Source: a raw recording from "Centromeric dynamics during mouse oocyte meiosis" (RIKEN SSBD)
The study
A collection of confocal time-lapses of mouse oocytes in meiosis, covering SUMO, PIAS ligases (SUMO E3 ligases), Sgo2, PP2A and centromeric cohesion. Sister recordings show PIAS2, PIAS3 and PIAS4 fusions.

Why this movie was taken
The file name suggests a localisation series for PIAS1; it was not selected for what it shows. One oocyte expresses mEGFP-PIAS1; no other treatment is stated. Left: fluorescence, a maximum projection of 17 planes 1.5 µm apart, mEGFP-PIAS1 green; magenta is unnamed, probably H2B-mCherry (chromosomes). Right: transmitted light, middle plane only. Scale 0.128 µm per pixel, field 33 µm, so only part of the oocyte is in view. 214 frames, about 3.02 min apart, 0 to 642.6 min from the start of recording; the stage at the first frame is not recorded. 112 frames are missing and black, so brief events may be lost. Whole-field jumps are probably microscope re-centring. Images are smoothed, gamma 0.8, with one fixed contrast per channel; bleaching is uncorrected. Projection flattens depth, so overlap of colours need not mean contact.

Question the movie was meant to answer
Where is PIAS1 in the oocyte relative to the chromosomes, and does its distribution change over the recording?

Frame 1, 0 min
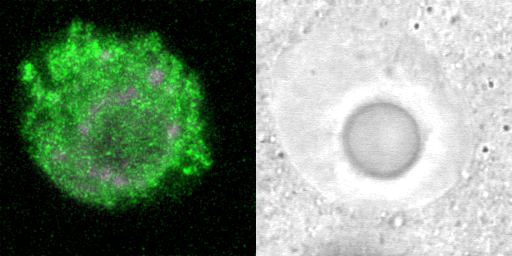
This mouse oocyte is still in prophase I, with its nucleus, the germinal vesicle, intact. Transmitted light shows a smooth nuclear boundary about 25 µm across, enclosing a nucleolus of about 10 µm, with granular cytoplasm outside.

mEGFP-PIAS1 is concentrated in the nucleus and nearly undetectable in the cytoplasm, as expected for an imported protein behind a working envelope. It fills the nucleoplasm as fine grains, with brighter patches toward the periphery, and is weaker over the nucleolus; the signal remaining there probably comes from nucleoplasm above and below it in the projection. The presumed H2B marks scattered clumps, some along the nucleolar rim, probably heterochromatin of chromosomes not yet condensed into compact bivalents. PIAS1 shows no clear enrichment on them.

In other work, PIAS proteins help UBC9 transfer SUMO to nuclear and chromosomal substrates. Oocytes hold prophase arrest through high cAMP and low CDK1 activity; when CDK1 rises, the envelope breaks down, chromosomes condense and a spindle forms. At anaphase I, separase cuts arm cohesin while Sgo2–PP2A protects centromeric cohesin. The recording can test whether PIAS1 disperses or binds chromosomes if meiosis resumes. The fusion is expressed exogenously, so its level may not match that of endogenous PIAS1.

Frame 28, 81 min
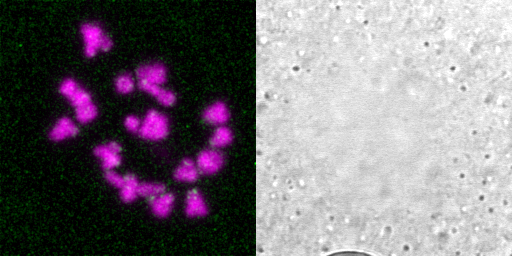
The oocyte has resumed meiosis: the germinal vesicle broke down between 18 and 24 min. At 18 min its outline, a shrinking nucleolus and about four fifths of the nuclear PIAS1 remained, with PIAS1 drawn into coarse threads. By 24 min the outline was gone, the nucleolus was reduced to a small remnant and PIAS1 had halved, what was left lying on and between the condensing chromatin. By 39 min nearly all of it had gone. PIAS1 probably escaped into the cytoplasm, with a chromatin-associated fraction perhaps released last. In a typical oocyte about 75 µm wide, a 25 µm nucleus would be diluted roughly thirtyfold, enough to bring the signal near background; degradation or bleaching could add to the loss.

The chromosomes condensed into compact bodies, probably bivalents, through CDK1 activity and condensins. Part of the presumed H2B brightening may be newly made fusion protein. Clustered at 54 min, they spread into an open arc by 81 min, probably as early prometaphase microtubules push them outward; the spindle is unlabelled.

PIAS1 then returns faintly to the chromosomes. Diffuse speckle at 54 min sharpens into foci at the edges or pointed ends of many bivalents, strongest at about 75–78 min and still present at 81 min. They may be centromeric, but no centromere marker confirms this. A sister oocyte shows the same end foci in early prometaphase, so they are probably not random specks.

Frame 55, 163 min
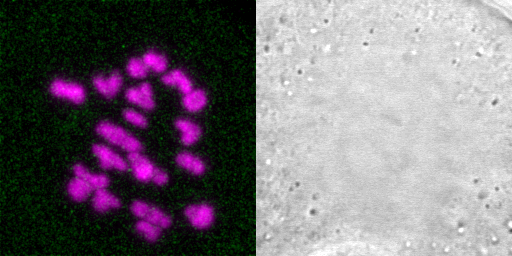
Spindle forces are probably now pulling on the bivalents from two sides. At 97 min the bivalents still formed the open arc, mostly as rounded bodies. Several were elongated by about 140–145 min, and by 163 min those in the middle lie roughly parallel, as expected if their homologous kinetochores are drawn toward opposite poles while chiasmata and arm cohesin hold them together. They remain spread over much of the former nuclear region, with no tight plate, so this is still prometaphase I. Mouse oocytes lack centrioles and typically take hours to build a bipolar spindle.

The PIAS1 foci at chromosome edges had largely gone by 97 min and have not returned. Weak mEGFP signal in the cytoplasm, which drops outside the cell edge, rose over the same period, so release from chromosomes explains their loss better than bleaching or degradation does; shifting depth or autofluorescence could contribute to the rise. PIAS1 therefore shows no stable enrichment on these chromosomes at this level of expression.

A faint PIAS1 patch also appears at about 160 min, off the chromosomes and some 9 µm from the centre of the array along the axis of the stretched bivalents. It is near the detection limit, so its identity is open.

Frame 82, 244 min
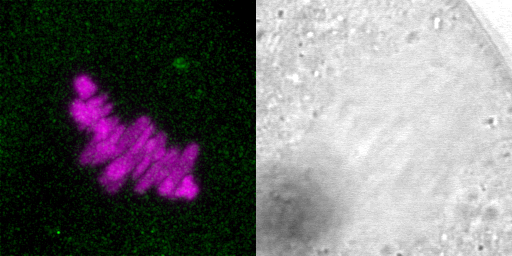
The spindle now holds most bivalents between two poles, bringing the oocyte into late prometaphase or early metaphase I. At 205 and 217 min the bivalents were elongated and broadly parallel but scattered. Between 223 and 244 min most packed side by side into a band about 20 µm wide, and the array shortened along the spindle axis from about 15 to 9–11 µm, as expected when opposing kinetochore pulls are resisted by arm cohesion and chiasmata. Faint streaks along the same axis in the granule-poor zone probably reflect spindle fibres. The late, rapid alignment fits the slow building of an acentriolar spindle. Between 217 and 244 min the bivalent axis also turned by about 60°, toward the nearby cell surface. That surface turned only about 10°, so the spindle itself probably rotated in the cytoplasm rather than the oocyte rolling in the image plane.

PIAS1 remains unenriched on chromosomes, but it probably marks the spindle poles. A faint patch, present from 181 min at the latest, lies 10–12 µm from the centre of the array on the bivalent axis and turns with it. From about 205 to 244 min a second, weaker patch sits at a similar distance on the opposite side of the chromosomes, giving a separation of about 22–26 µm, plausible for a meiosis I spindle. A pair facing each other across the plate is harder to explain as a stray mEGFP aggregate, although no pole marker confirms it.

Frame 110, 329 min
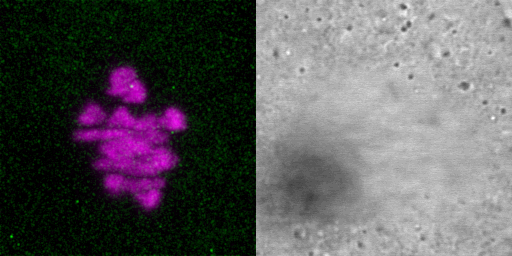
The oocyte remains in metaphase I or late prometaphase I: the spindle keeps its bivalents under tension, and no two separated chromosome sets mark anaphase I. This is about 5.1 h after envelope breakdown, when mouse oocytes commonly still await APC/C-driven separase activity. The bivalents still lie broadly parallel and stretched, but the array is ragged at 329 min, with a clump set apart at one end and rounded bodies on either flank. These may be poorly aligned or tilted bivalents; early separation of homologues is possible but unproven.

The bivalent axis turned about 60° further in the same sense, about 45° of it by 272 min and the rest by about 290 min, and faint fibre-like streaks turned with it. This turn leads away from the nearby surface, weakening the idea of directed rotation toward the cortex. A dark body beside the chromosomes shifted only about 20° meanwhile, so the spindle probably kept rotating inside the cell more than the oocyte rolled.

The main PIAS1 patch followed the axis about 11–12 µm from the centre of the plate, strengthening the spindle-pole reading, then faded from about 272 min and was undetectable by about 293 min. The partner patch on the far side was no longer detectable. Isolated PIAS1 specks now lie both on and away from chromosomes, so they do not show centromeric recruitment.

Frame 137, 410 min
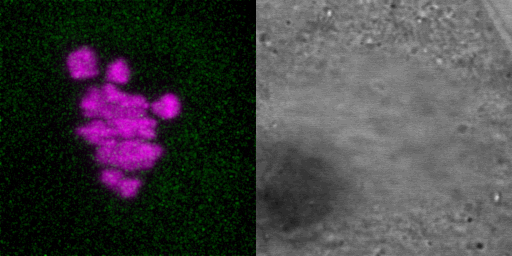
The oocyte is still holding in metaphase I or late prometaphase I, about 6–6.6 h after envelope breakdown. Most bivalents stay stretched and parallel along the spindle axis, and fibre-like streaks persist in the granule-poor zone. No two opposing chromosome sets form, so anaphase I is not visible.

Within this stable array the outlying bodies keep moving. The flank body opposite the dense group moves off by 344 min, returns to its edge by 368 min and is nearly detached again at 410 min. Two bodies at one end are apart at 344 min but touching later. Such reversals suggest fluctuating kinetochore pulls or tilting, and argue against coordinated homologue separation. The clump at the other end resolves into two bodies with a widening gap, which could be two poorly aligned bivalents or prematurely separated homologues. Poorly attached chromosomes can delay APC/C activation through the spindle checkpoint, which may be happening here.

PIAS1 remains faint and diffuse; its specks do not persist on particular chromosomes. A slight cytoplasmic rise could reflect continued synthesis or shifting depth.

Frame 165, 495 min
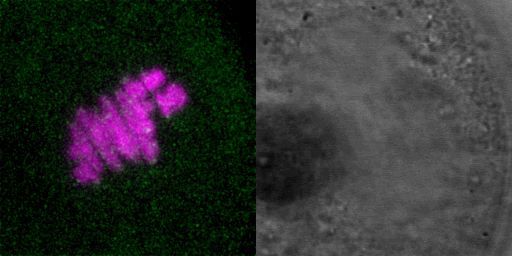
PIAS1 now begins to return to the chromosomes. The array carried no excess over its surroundings up to about 434 min; a faint haze lies over it from about 443–459 min and breaks into specks from 471 min, some near bivalent ends at 480–495 min. The surrounding cytoplasm stays essentially level and the presumed H2B signal does not brighten, so this is probably local recruitment rather than overall build-up of fusion protein or bleed-through. The specks are still too faint to place at centromeres.

The oocyte still holds in metaphase I or late prometaphase I, about 7.9 h after envelope breakdown, but its chromosomes are better aligned. The two bodies at one end of the array, spread apart along the spindle axis at 425 min, had been drawn into or against the main band by 480 min, probably as kinetochore attachments were corrected. At the opposite end, bodies that were apart at 410 min met at 453 min, and two rounded bodies stayed outside the band at 480 and 495 min. This reversal weakens premature homologue separation, and these outliers may still sustain checkpoint signalling.

The bivalent axis turned about 50–60°, mostly by 480 min, with the fibre-like streaks turning alongside at first. It now runs roughly parallel to the nearest visible surface. That surface turned only about 15°, so most of this is probably spindle rotation within the cell, and it does not bring a pole closer to that cortex.

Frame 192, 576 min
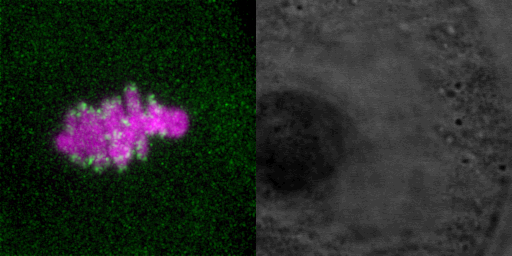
PIAS1 is now clearly enriched at the outer ends of bivalents, probably at their centromeres. The faint specks at 495 and 507 min become clear end foci by 531–537 min and bright clusters by 576 min. Most form two rows facing opposite poles, about 7–8 µm apart, where centromeres of stretched telocentric mouse bivalents should lie (PMC8486315 for the telocentric karyotype). Several foci inside the array may belong to tilted or overlapping bivalents, and the rounded bodies at both ends carry few. The signal over the chromosomes roughly triples above its surroundings while the cytoplasm rises only modestly, so local binding has probably increased, though accumulating fusion protein may have helped. PIAS1 could promote SUMOylation there, but activity is not measured.

The flank body, distinct at 507–537 min, is no longer separate from 546 min, and the end bodies now line up with the band, so alignment is improving. The axis turned again by about 20°, mostly after 537 min. No chromosome sets have separated, so this is still metaphase I, about 9.2 h after envelope breakdown.

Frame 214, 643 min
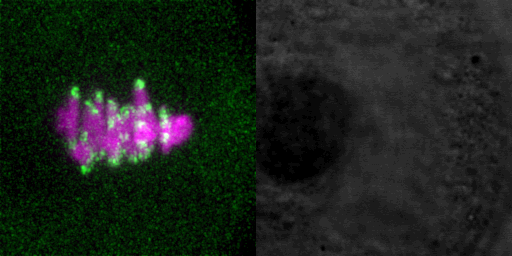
PIAS1 keeps accumulating at the bivalents' outer ends, probably at centromeres. The bivalents resolve into separate parallel columns by 588 min, and their end foci, some in pairs, brighten through 631 and 643 min while cytoplasmic signal barely rises. That favours local binding over simple build-up of fusion protein. The brightest foci reach the display limit by the end, so their late rise is underestimated. Foci inside the array persist, so binding may not be exclusively centromeric.

The spindle still holds the bivalents under tension, with the foci rows about 8 µm apart. A few PIAS1-tipped ends protrude poleward and change between frames, suggesting fluctuating kinetochore pulls. The rounded end body has foci only along its inner side, two of them facing opposite poles at 631 min. It is therefore probably arms extending sideways from an aligned bivalent rather than a misaligned chromosome, which weakens the earlier checkpoint explanation.

The recording ends without visible anaphase, about 10.3 h after envelope breakdown. PIAS1 thus goes from nucleoplasmic to dispersed, binds chromosome edges briefly in early prometaphase, and then accumulates late at bivalent ends. Its function there, and the cause of the long metaphase, remain untested.

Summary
This mouse oocyte resumed meiosis and reached metaphase I, but did not visibly enter anaphase. At 0 min the intact germinal vesicle held PIAS1 in the nucleoplasm. The envelope broke down between 18 and 24 min, probably as CDK1 activity rose; PIAS1 dispersed by 39 min while the chromosomes condensed into bivalents. The bivalents spread into an arc by 81 min, with faint PIAS1 foci at their edges that had largely gone by 97 min. They began stretching at about 140–145 min, and between 223 and 244 min most packed into a parallel band, as expected when an acentriolar spindle pulls homologous kinetochores toward opposite poles against arm cohesion and chiasmata. The array stayed ragged, with outlying bodies moving in and out, and alignment improved from about 480 min. Its axis turned repeatedly, and far more than the nearby cell surface or a dark reference body did, so the spindle probably rotated inside the cell. PIAS1 began returning to the chromosomes at about 440–460 min, formed clear foci at bivalent ends by 531–537 min, and brightened through 643 min, mostly in two rows facing opposite poles. Anaphase had still not begun about 10.3 h after breakdown, for reasons the movie does not test.

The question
The movie answers this partly: the redistribution is clear, but the exact chromosomal site is not. PIAS1 fills the nucleoplasm without clear enrichment on the chromatin clumps (0 min). After envelope breakdown it is mostly dispersed and faint, with transient foci at chromosome edges that peak at about 75–78 min and no enrichment from about 127 to 434 min. From about 440–460 min it rises on the chromosomes while the cytoplasm stays level, and from 531 to 643 min it sits clearly at the bivalents' outer ends. The position fits centromeres of telocentric chromosomes, but there is no centromere marker, and some foci lie inside the projected array. The three sister mEGFP-PIAS1 oocytes repeat nuclear signal, dispersal and late chromosomal foci, so the sequence is not peculiar to this cell. All express exogenous protein, so weak early binding may be missed and endogenous PIAS1 may differ.

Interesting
1. PIAS1 binds bivalent ends hours after they align. In the sister oocytes chromosomal signal also starts to rise between about 435 and 490 min of recording: before anaphase in one, during a metaphase that lasts to the end in another, and around anaphase in the third, where strong foci follow by 531 min. Onset therefore seems to follow time in maturation more than an unusually long metaphase, although accumulation of the fusion remains possible. Stain endogenous PIAS1, SUMO and a centromere marker in timed oocytes, and compare mEGFP alone and several expression levels.

2. Anaphase I is absent by 643 min, about 10.3 h after breakdown. In one published study 88% of control oocytes had extruded a polar body by 9 h (PMC8486315), and two of three sister oocytes began anaphase here, at about 426 and 540 min; the third had not by 656 min. Expressing the fusion therefore does not always block anaphase. Persistent checkpoint signalling, a higher PIAS1 dose or phototoxicity could delay it. I am confident of the delay but not of any cause. Compare uninjected and catalytically inactive PIAS1 oocytes at matched illumination, stain for MAD2, and inhibit MPS1.

3. A faint PIAS1 patch lay on the bivalent axis 10–12 µm from the centre of the array, from 181 min at the latest until about 281 min, and turned with the axis. A weaker partner faced it across the chromosomes from about 205 to 244 min, 22–26 µm away. The pair favours transient spindle-pole association over an aggregate; my confidence is moderate, because the partner is near the detection limit. Image PIAS1 with pericentrin and tubulin, and test whether paired patches recur across oocytes.

